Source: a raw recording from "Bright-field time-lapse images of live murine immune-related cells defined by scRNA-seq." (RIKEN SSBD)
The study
The depositors filmed single live mouse cells in bright field, then isolated each with an automated cell picker and profiled it by single-cell RNA sequencing, which gave its type. One set covers three cell lines (T cell, leukemia, hematopoietic progenitor); the other covers primary peripheral blood mononuclear cells (CD4+ T, CD8+ T and B cells).

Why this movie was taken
It is one of many single-cell recordings pairing live appearance with a sequencing-defined type, and was not chosen for any event. It shows one primary CD8+ T cell; any other cell in view is of unknown type. Greyscale transmitted light, one focal plane, Nikon Ti2-E inverted microscope, 20x objective; there is no fluorescent marker, and brightness is optical contrast that depends on focus. 30 frames, 1 min apart, 0 to 29 min. The field is 32 x 32 µm, enlarged 4x (bicubic) from 100 x 100 pixels to 0.08 µm per pixel, so fine detail is limited; contrast is fixed and no frames were dropped or averaged. The crop appears to be re-centred on the cell in each frame (inferred), so travel cannot be read from position, and neighbours or debris may shift because the crop moves. No treatment, stimulus or control is recorded; medium, temperature and substrate are unknown.

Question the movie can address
What do the cell's shape, outline and internal contrast look like over 29 min, and do they change?

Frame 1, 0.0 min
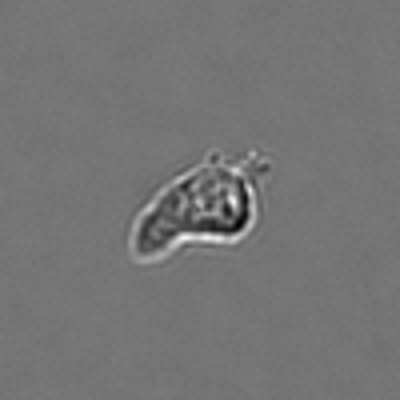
A single primary mouse CD8+ T cell is being filmed before sequencing gives its identity. At rest, such a lymphocyte is typically a small sphere, mostly nucleus, with a thin rim of cytoplasm under a contractile actin cortex. In other work, T cells that polarize push out an actin-rich front, while myosin II contracts the rear and often gathers it into a uropod, with the nucleus usually in the cell body between them. The recording asks whether this cell's shape and internal contrast hold or change over 29 min, with no recorded stimulus.

The cell is already polarized: it is about 11 µm long, with a bulky body tapering into a blunt, smooth-edged lobe and a concave flank. Holding that shape against cortical tension requires an asymmetric cytoskeleton, so this is not a resting sphere. The coarsest internal contrast lies in the bulky part, which probably holds the nucleus and crowded organelles. The lobe is more uniform but keeps the same thick rim, so nothing here shows that it is thinner; it could be a uropod or a protrusion. A small knob and a cluster of specks sit at the bulky end. They could be ruffle tips of a leading edge, retraction remnants or attached debris. One frame cannot settle the direction of movement, but the continuous outline gives no clear sign of cell death.

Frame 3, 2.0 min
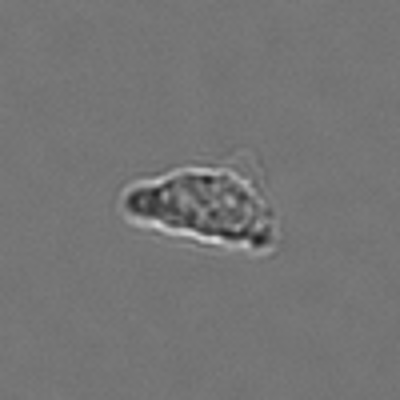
The T cell is crawling with its bulky, speckled end in front and its smooth tapered lobe behind, while it remodels its cortex within a minute. The faint background texture slides past the cell between frames, which shows that, if the dish itself held still, the cell moves about 8 µm in each minute, roughly two-thirds of its length; the lobe points almost straight back along the path. By 1 min the concave flank has nearly straightened and the smooth, thick margin of the bulky end has broken into an irregular, speckled edge. By 2 min a faint veil reaches beyond that end, while the opposite lobe has narrowed into a compact, necked tip and the long axis has swung round. The cell's overall length changes little.

A broad, ruffling edge ahead of a narrow, contractile uropod is the usual layout of a migrating T cell (PMC4649030). Here branched actin probably pushes out the veil and myosin II probably squeezes the necked tip, though neither protein is labelled. The weaker internal contrast may mean flattening, but a focus shift would look similar.

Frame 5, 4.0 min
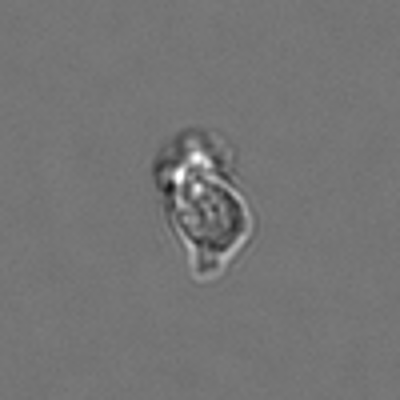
The T cell turns sharply, bending its path by about 80° at 3 min, and contracts and re-extends through the turn without becoming a sphere. By 3 min it has shortened from about 12 to 9 µm, drawing the necked tip into a wedge against a rounded, granular body. By 4 min it is about 12 µm long again, about 60° from its 2 min axis. A short, blunt protrusion now extends from the oval body, which probably contains the nucleus, while blurred, high-contrast lobes crowd the opposite end.

The wedge trails the motion up to 3 min. The cell then moves about 10 µm toward the end with the blurred lobes, so the lobes lie at the front and the blunt protrusion at the rear, probably the uropod re-formed from the wedge, although one-minute gaps leave that match uncertain. This fits a turning cell in which actin assembly takes over another part of the cortex while myosin II pulls in the rear. The lobes are probably ruffles lifted out of the focal plane, and blebs are also possible.

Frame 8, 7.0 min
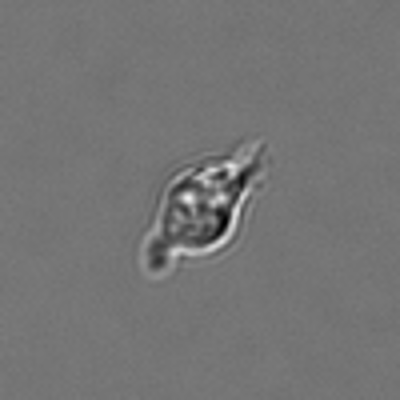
The T cell keeps crawling on roughly one heading while both ends remodel within a minute, so polarity is steadier than its outline. It covers about 4, 13 and 11 µm in the three minutes, with its long axis wobbling by 35-50°, and each time the ragged end leads and the smooth end trails. The smooth end draws into a narrow knob by 5 min, merges into a broad, blunt base at 6 min, then pinches into a necked knob by 7 min. The opposite end changes from lobes to a ragged, mottled edge, then a high-contrast dome, then thin streaks that bring the cell to about 14 µm. Because the smooth end stays sharp while the dome blurs, that end probably lifted off the focal plane and came down again, as ruffles do.

The trailing knob is therefore a good candidate for a myosin II-squeezed uropod, and the ragged end for an actin-driven front making short-lived protrusions. The streaks point along the path and lie ahead of the body, so they are probably thin protrusions or folds of the front and not retraction fibres left by a trailing end.

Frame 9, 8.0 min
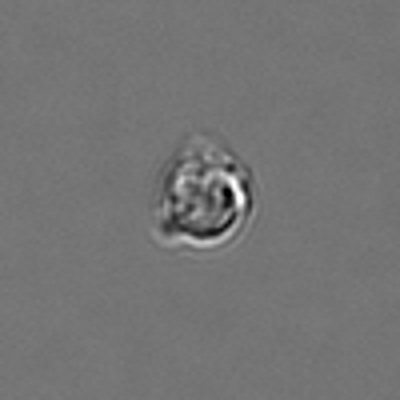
The T cell pulls in both ends within a minute, shortening from about 14 to 9 µm, yet it travels about 14 µm in that minute on the same heading, so contraction does not stall it. Its cortex stays asymmetric and it does not round up completely. The knob, still trailing, shrinks to a short stub at the same corner of the body, as expected if myosin II contraction draws the uropod in, though tilting out of focus could hide part of it. At the other end the thin streaks are gone. A faint, broad veil now tapers from the body, turned by a few tens of degrees from where they pointed, and seems to continue as a narrow rim along one flank.

A wide sheet replacing the streaks fits an actin-driven front that collapsed and spread again to one side of the course. The strong curved edge inside the rim probably marks the thick, rounded cell body, containing the nucleus, against this thinner margin.

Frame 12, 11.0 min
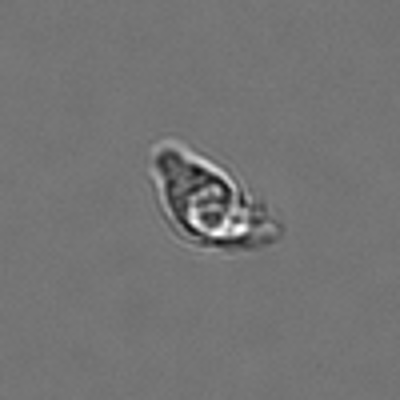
The T cell steers along a curve while its length cycles, keeping a knobbed rear behind a ragged front. Its path bends by about 70° over these three minutes at 8-13 µm per minute, and the knob swings by about 65° in the same sense, so this is a crawling cell turning and not a loose cell pivoting on the spot. From about 9 µm at 8 min it stretches to 13 µm at 9 min, shortens to roughly 10 µm, then reaches 13 µm again, which suggests alternating actin protrusion and myosin II contraction.

The full, necked knob is back by 9 min where the stub was, so my 8 min reading of a drawn-in uropod should be softened: it may only have tilted out of focus. By 11 min the neck has widened into a smooth taper, probably as cytoplasm and cortex redistribute between knob and body.

The cell heads off toward the flank beside the 8 min veil and not toward the veil itself, so that sheet was a short-lived side protrusion. Ribbed, ruffle-like folds lead at 9 min, collapse to a point by 10 min and are replaced by a thin, blunt lobe. The rounded, ring-like compartment near the front may be the nucleus or a raised fold.

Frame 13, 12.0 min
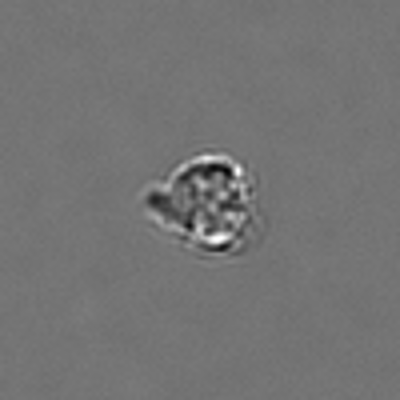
The T cell shortens again, from about 12.5 to 9 µm, while its body widens, as expected if cortical myosin II tension pulls the ends in and pushes cytoplasm into a rounder body. Some of the apparent shortening could instead come from the cell tilting on end. It still travels about 13 µm in this minute, so the contraction is part of its crawling and not a pause.

Polarity survives the contraction. A short, tapered stub, probably the uropod, trails opposite a ragged, speckled leading margin, and its notch with the body has sharpened on one flank. The thin lobe at the front is gone, and small, irregular bumps span a broader edge, consistent with that protrusion collapsing into small ruffles. The stub has swung by roughly 45° and the path has bent by about 30° in the same sense, so the cell has steered and carried its rear round behind it.

The ring-like compartment has given way to a mottled interior. A nucleus would not dissolve in a minute, so the ring was more likely a raised fold, although a focus change could also hide a nuclear outline.

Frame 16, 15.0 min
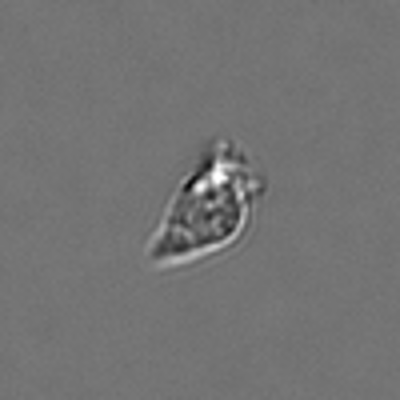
The T cell tries out one side of its cortex, abandons it and turns the other way, so polarity turns faster than it is lost. By 13 min a ribbed, fan-like protrusion about 3 µm long extends almost sideways from the earlier axis, leaving the cell bent between it and a smooth lobe that trails the motion. By 14 min the fan has gone, the path has bent by about 75° away from it, and the cell is a straight, 13 µm ellipse with thin projections leading and a smooth, blunt end behind. Actin assembly probably competed between two cortical patches, and the fan's side lost. The cell is slow through this turn, at about 6-7 µm per minute, as would be expected if two fronts pull apart. The new rear may be the old lobe swung round or membrane from the fan's side, because one-minute gaps do not let me trace either.

From 14 to 15 min the axis changes little and the cell speeds up to about 14 µm per minute on a steady heading. The smooth trailing end tapers to a point, as myosin II squeezing of a uropod could produce, while the leading projections give way to knobby, high-contrast folds, probably ruffles lifting out of focus.

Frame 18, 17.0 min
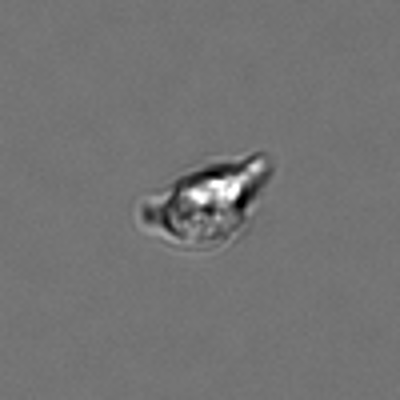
The T cell moves its protrusive activity around the cortex while a compact end trails, so polarity persists as it crawls about 10 µm in each minute. By 16 min the knobby folds have given way to a thin, mottled veil that caps the leading side of the body and continues as a ragged margin along one flank; the other flank bulges smoothly and the pointed rear is a short stub. This fits actin assembly spreading sideways as the front steers.

By 17 min the veil is gone, and a narrow, tapering protrusion extends forward from a high-contrast ridge across the body, probably membrane folded or lifted out of focus as the sheet collapsed. The stub is now a necked knob about 12 µm from that tip, consistent with myosin II squeezing a uropod. It lies behind the direction of travel in both frames, so the ends have kept their roles. The axis swings about 30° one way, then roughly 60° back, whereas the path bends by about 40° and then only 15° back, so part of the swing is the body and rear changing shape around a steadier course.

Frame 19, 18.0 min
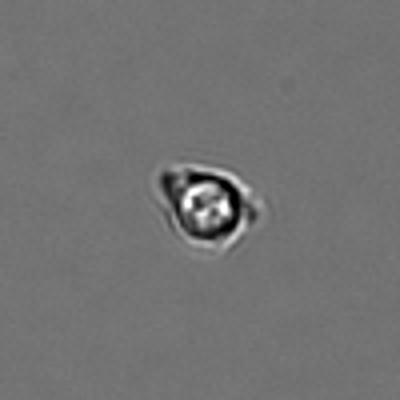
The T cell collapses its protrusion and contracts into its most compact outline so far while it turns sharply: its path bends by almost 90°, yet it still covers about 13 µm in the minute. It shortens from about 12 to 9 µm, and the tapering protrusion is gone, as expected if cortical myosin II tension briefly outweighs actin-driven extension as one front is given up for another. A nearly circular body about 5-6 µm across now has a thick, even, high-contrast rim, which suggests that cytoplasm has been pushed into a taller, more spherical shape, though a focus shift or the cell tilting on end would also strengthen the rim. The patchy interior probably includes the nucleus, but no nuclear boundary can be identified.

Polarity is weakened but not erased: a broad wedge and a small hooked nub remain on opposite sides. The wedge points straight back along the path, so it is the rear, probably the uropod with its neck widened; the nub faces forward and may be a remnant of the collapsed front or the start of a new one. Both ends have turned about 45° in the same sense as the path. This resembles the shortenings at 3, 8 and 12 min, and the continuous outline gives no clear sign of death.

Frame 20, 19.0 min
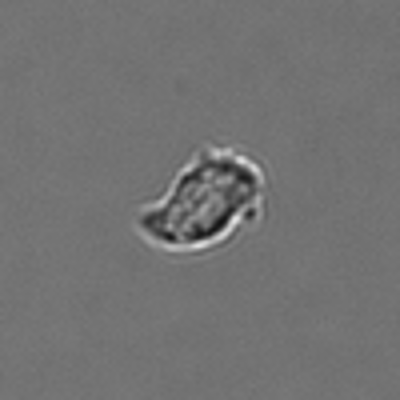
The T cell re-extends from its compact state within a minute while crawling on by about 8 µm, so the contraction at 18 min was reversible, like the earlier shortenings, and not the start of lasting rounding. It lengthens from about 9 to 11 µm into a comma shape, with one flank concave and the other smoothly convex. The thick, high-contrast rim thins and the interior becomes finely mottled. This fits a tall, rounded body relaxing and spreading, although a focus shift could contribute; the nucleus still cannot be outlined.

The smooth, tapered end trails the motion, so it is probably the uropod again, behind a broad end carrying small bumps that may be new actin ruffles. The taper points about 50° away from the earlier wedge, and the path has bent by about 40° in the same sense, whereas a speck remains where the nub was, so the cell probably bent or reshaped its cortex while steering instead of turning as a rigid body. The speck may be the nub's remnant, or attached debris.

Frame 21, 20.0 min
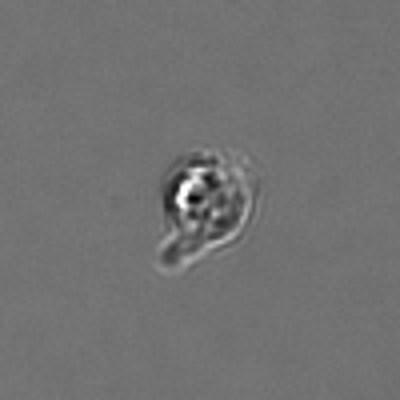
The T cell gathers its body into a broad, rounded mass and squeezes its trailing end into a necked knob as its path bends by another 55° or so. Its length stays near 10-11 µm, but the body widens from roughly 5.5 to 7 µm, as expected if myosin II tension narrows the neck and pushes cytoplasm forward. It travels about 10 µm in the minute, with the knob pointing straight back.

The knob points about 40° away from the taper, in the sense of the turn, and the notch stays on the same flank. Both structures trail the motion, so they are probably one uropod changing shape, though a knob could have formed afresh.

The flank above the notch now has a very strong crescent and a reversed edge contrast, while the knob and opposite flank stay outlined. That side has probably risen out of focus as a lobe or membrane fold. The leading margin, away from the knob, is faint and speckled, perhaps thin ruffles. The speck beside the body is no longer visible, so its origin remains unresolved.

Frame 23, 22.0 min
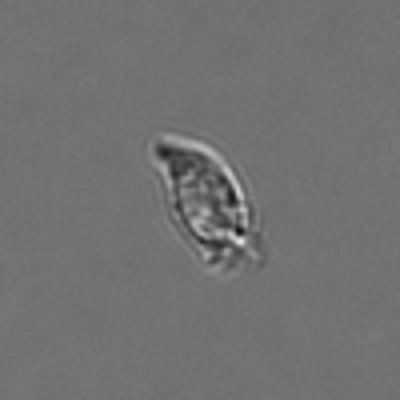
The T cell makes another sharp turn, bending its path by roughly 90° in two minutes and swinging its polarity axis by about 105° with it, then elongates. It crawls about 10 and then 13 µm per minute, and the knob trails in both frames and turns in the same sense at both steps, so it is probably one uropod followed through the turn. By 22 min its neck has opened into a smooth, beak-like taper, as at 11 min, probably as myosin II squeezing of the neck eases.

At the leading end, a small cluster of lobes at 21 min gives way to thin, ragged projections, consistent with actin-driven folds collapsing and re-forming. The body slims from a roughly 6 µm round mass to about 5 µm as the cell lengthens from 10 to 13 µm.

The cell also reshapes as it turns: the strong crescent shifts to the other flank relative to the knob by 21 min, then fades, so height or membrane folding was probably redistributed. The rounded compartment at 21 min also disappears, so it is not a reliable nuclear outline.

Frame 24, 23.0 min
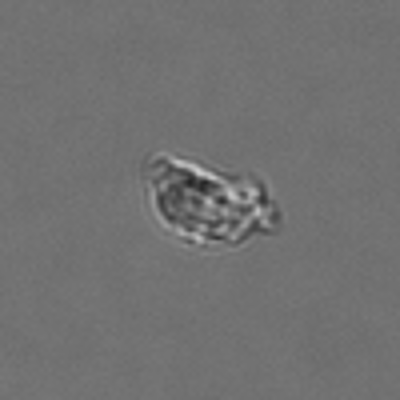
The T cell crawls on by about 13 µm with little change of course, shortening slightly, from about 13 to 12 µm, and broadening to roughly 6 µm, so it is reshaping both ends while keeping a long axis. The smooth beak at the rear loses its bulk: only a faint, hooked tip remains, set off by a small notch from a now rounded shoulder of the body. This fits cytoplasm being drawn from the uropod into the body under myosin II tension, although part of the tip may have tilted out of focus.

At the leading end, the ragged projections are replaced by a compact, lumpy cluster beyond a straight, high-contrast ridge, with a small rounded lobe on the adjoining flank. Actin-driven folds have probably collapsed and bunched there. The axis turns by about 30°, more than the path, which bends by only some 10°, continuing the remodelling without rounding up.

The two ends look more alike than at 22 min, but the cell moves toward the cluster and the hooked tip trails, so polarity has not reversed. The mottled interior still gives no reliable nuclear outline.

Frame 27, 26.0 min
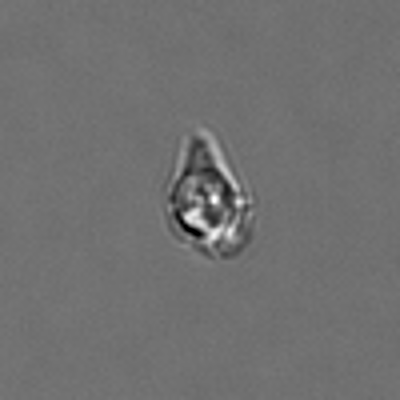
The T cell zigzags as it crawls 10-16 µm per minute, always with a ragged end leading a smooth one, so polarity persists although heading does not. The path bends by about 70° one way, then about 45° back, then hardly at all. The smooth trailing end is a necked knob at 24 and 25 min and a broad cone by 26 min; its axis turns by roughly 75°, then 65° back, then about 45° forward again. The first two swings go with turns of the path, as competing actin-driven fronts could produce; the third does not, so the rear or body probably moved on its own.

The ragged end changes from a thin spike along one flank to a folded wedge with a frilled margin, then a thin, rounded veil, as expected of short-lived ruffles. By 26 min the cell has shortened from about 12 to 10.5 µm, and its body forms a compact, 5 µm round mass with a strong crescent beside the veil. Cortical contraction probably made the body taller, though focus could contribute. The mass may contain the nucleus, but earlier rings vanished within a minute.

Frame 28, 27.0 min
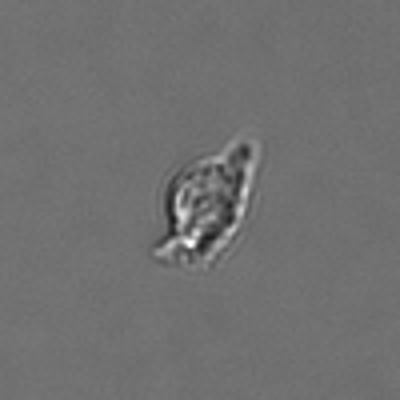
The T cell steers round again and re-extends from about 10.5 to 12 µm, so the compaction at 26 min was another brief contraction. It travels about 15 µm in this minute, among its fastest so far. The broad trailing cone has narrowed into a small knob, with a notch on one flank and a nearly straight margin on the other. This fits myosin II squeezing the uropod's neck unevenly, though a tilted knob could look similar.

At the leading end, the rounded veil is replaced by a ragged, fringed edge with a thin spike at one corner, probably ruffles collapsing and re-forming as actin assembly shifts.

The knob turns about 40° around the body, the protrusive margin and the high-contrast flank turn roughly 60°, and the path bends by about 35°, all in the same sense. The front therefore leads the turn and the rear follows, instead of a loose cell spinning in place. The strong crescent softens into a thinner edge and the compact round mass becomes evenly mottled, probably because the body has flattened, although focus could contribute. That mass therefore cannot be taken as a nuclear outline.

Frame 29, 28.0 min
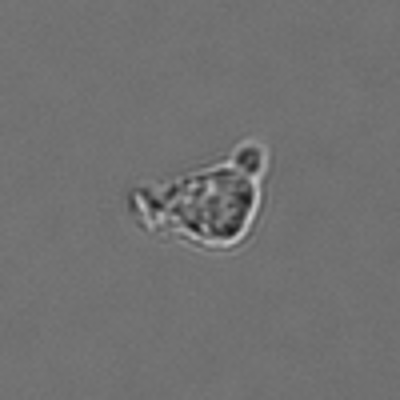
The T cell continues to steer in the same sense: its path bends by another 35° or so over about 15 µm, and its protrusive end moves ahead of the turn while its rear nearly keeps its orientation. The front moves about 60° around the body, but the knob's direction changes by only about 10°, leaving the cell bent with the knob at one corner. Actin assembly probably shifted toward the side where the thin spike stood, so that the front sets the new course before the rear swings in behind it.

The knob has become a round bead about 2 µm across, now notched on both flanks. This fits myosin II closing the uropod's neck more evenly, and supports this being the same rear end. The fringed edge has narrowed into a mottled taper ending in a short, high-contrast ridge, probably a ruffle or folded membrane.

Length falls only slightly, from about 12 to 11 µm. The high-contrast flank has gone and a smooth, even rim surrounds most of the body, suggesting that its raised side settled, though focus could contribute. The mottled interior still shows no reliable nuclear outline.

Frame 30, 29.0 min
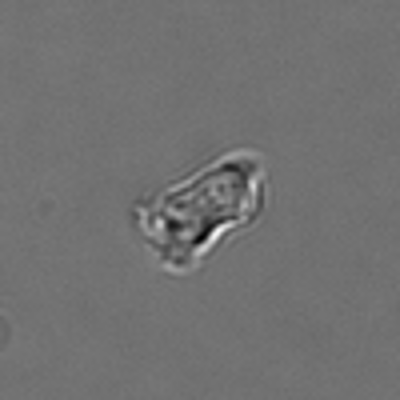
The T cell widens both ends and straightens from the bent shape at 28 min, bringing its front almost opposite its rear at little change in length (about 11-12 µm), as it moves another 14 µm and curves further the same way. The narrow leading taper has become a ragged edge about 6 µm wide, with a small spike at one corner and a rounded lobe at the other, probably actin assembly spreading the front sideways. The bead-like knob has merged into a blunt corner that still trails the motion, as if the uropod's neck relaxed. A thin rim outside a high-contrast ridge there could be a fold or a small rear protrusion, but the cell has not reversed.

The convex flank is now concave, with a very strong edge, suggesting cytoplasm moved toward the ends and that side steepened or folded, though focus could contribute.

Across 29 min, the cell repeatedly shortens and re-extends without lasting rounding or clear signs of death. Judged against the fixed background texture, it crawls about 320 µm along a winding path, ending about 180 µm from its start, at a mean of 11 µm per minute. The smooth end trails and the ragged end leads in every minute, so its polarity outlasts any one shape; the nuclear outline stays unresolved.

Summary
In other work, a migrating T cell pushes out an actin-rich, ruffling front while myosin II contracts the rear into a uropod (PMC4649030). This CD8+ T cell behaves consistently with that arrangement, although neither protein is labelled. It crawls throughout: the faint background texture slides past it, showing about 320 µm of winding path in 29 min, about 180 µm net, at a mean of 11 µm/min (range 4-16). The ragged end, with short-lived veils, folds and spikes, leads; the smooth end, often a necked knob that is probably the uropod, trails in every one of the 29 steps. Both ends remodel within a minute. The cell shortens to about 9 µm at 3, 8, 12 and 18 min, as cortical contraction could produce, and re-extends within 1-2 min, reaching about 14 µm at 7 min. At its most compact, at 18 min, a circular body still carries a trailing wedge and a nub. Its path bends sharply, by 70-90°, at 3, 13, 17, 20 and 23 min, and the polarity axis turns with it. At 29 min the cell is still polarized, with no clear sign of death.

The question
The movie answers most of this. Shape and outline clearly change: the cell is a tapered lobe at 0 min, compact with a stub and faint veil at 8, compact with two projections at 18, an irregular ellipse at 23 and a broad-ended, concave-flanked form at 29. Changes are repeated and reversible, with no steady trend in shape, and front-rear asymmetry persists. Internal contrast also changes, from mottled to a thick-rimmed ring at 18 min and back to mottled by 19, but one focal plane cannot separate changes in cell height, tilt or organelle position from focus. No nuclear outline is reliable. Re-centring hides travel in the cell's position, but not in the background. Slow drift of the dish or medium could add a little to the speed; it could not make the travel follow the knob at every turn.

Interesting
1. The cell is highly motile without a recorded stimulus, and speeds up from a mean of about 9.5 µm/min in the first 9 min to 13 in the last 10. In other work, resting naive T cells are round, serum can polarize them transiently, and human naive CD4+ cells move at about 14 µm/min when crawling on ICAM-1 and 6 when swimming (PMC10562802). Motility here may come from antigen experience, serum, substrate or handling; its cause is a guess. It is not unique: two other CD8+ cells in this dataset are similarly polarized and mobile, a third is rounder, and a B cell stays round and almost still. The cell's own transcriptome (*Cd44*, *Sell*, *Ccr7*) could be compared with rounder CD8+ cells.

2. Strong shortenings recur 4-6 min apart (3, 8, 12, 18 min), but later ones are weaker. They are not pauses: speed shows no relation to length, and the cell covers about 13 µm in each of the minutes ending at 8, 12 and 18 min. They could reflect myosin II contraction and actin extension in turn, or repeated tilting. I am fairly sure of the shortening, but not of a rhythm. Faster 3D imaging with labelled actin and myosin, then myosin or ROCK inhibition, would test this.

3. The rear follows the front. The knob lies on average within about 12° of straight back along the minute just travelled, but about 32° off the minute to come, so new headings probably start at the front and the rear swings in behind within about a minute. At 28 min this is visible: the front has moved about 60° while the knob has barely turned. Confidence is moderate at one-minute sampling; faster imaging with labelled uropod and adhesion markers would show what steers the cell.

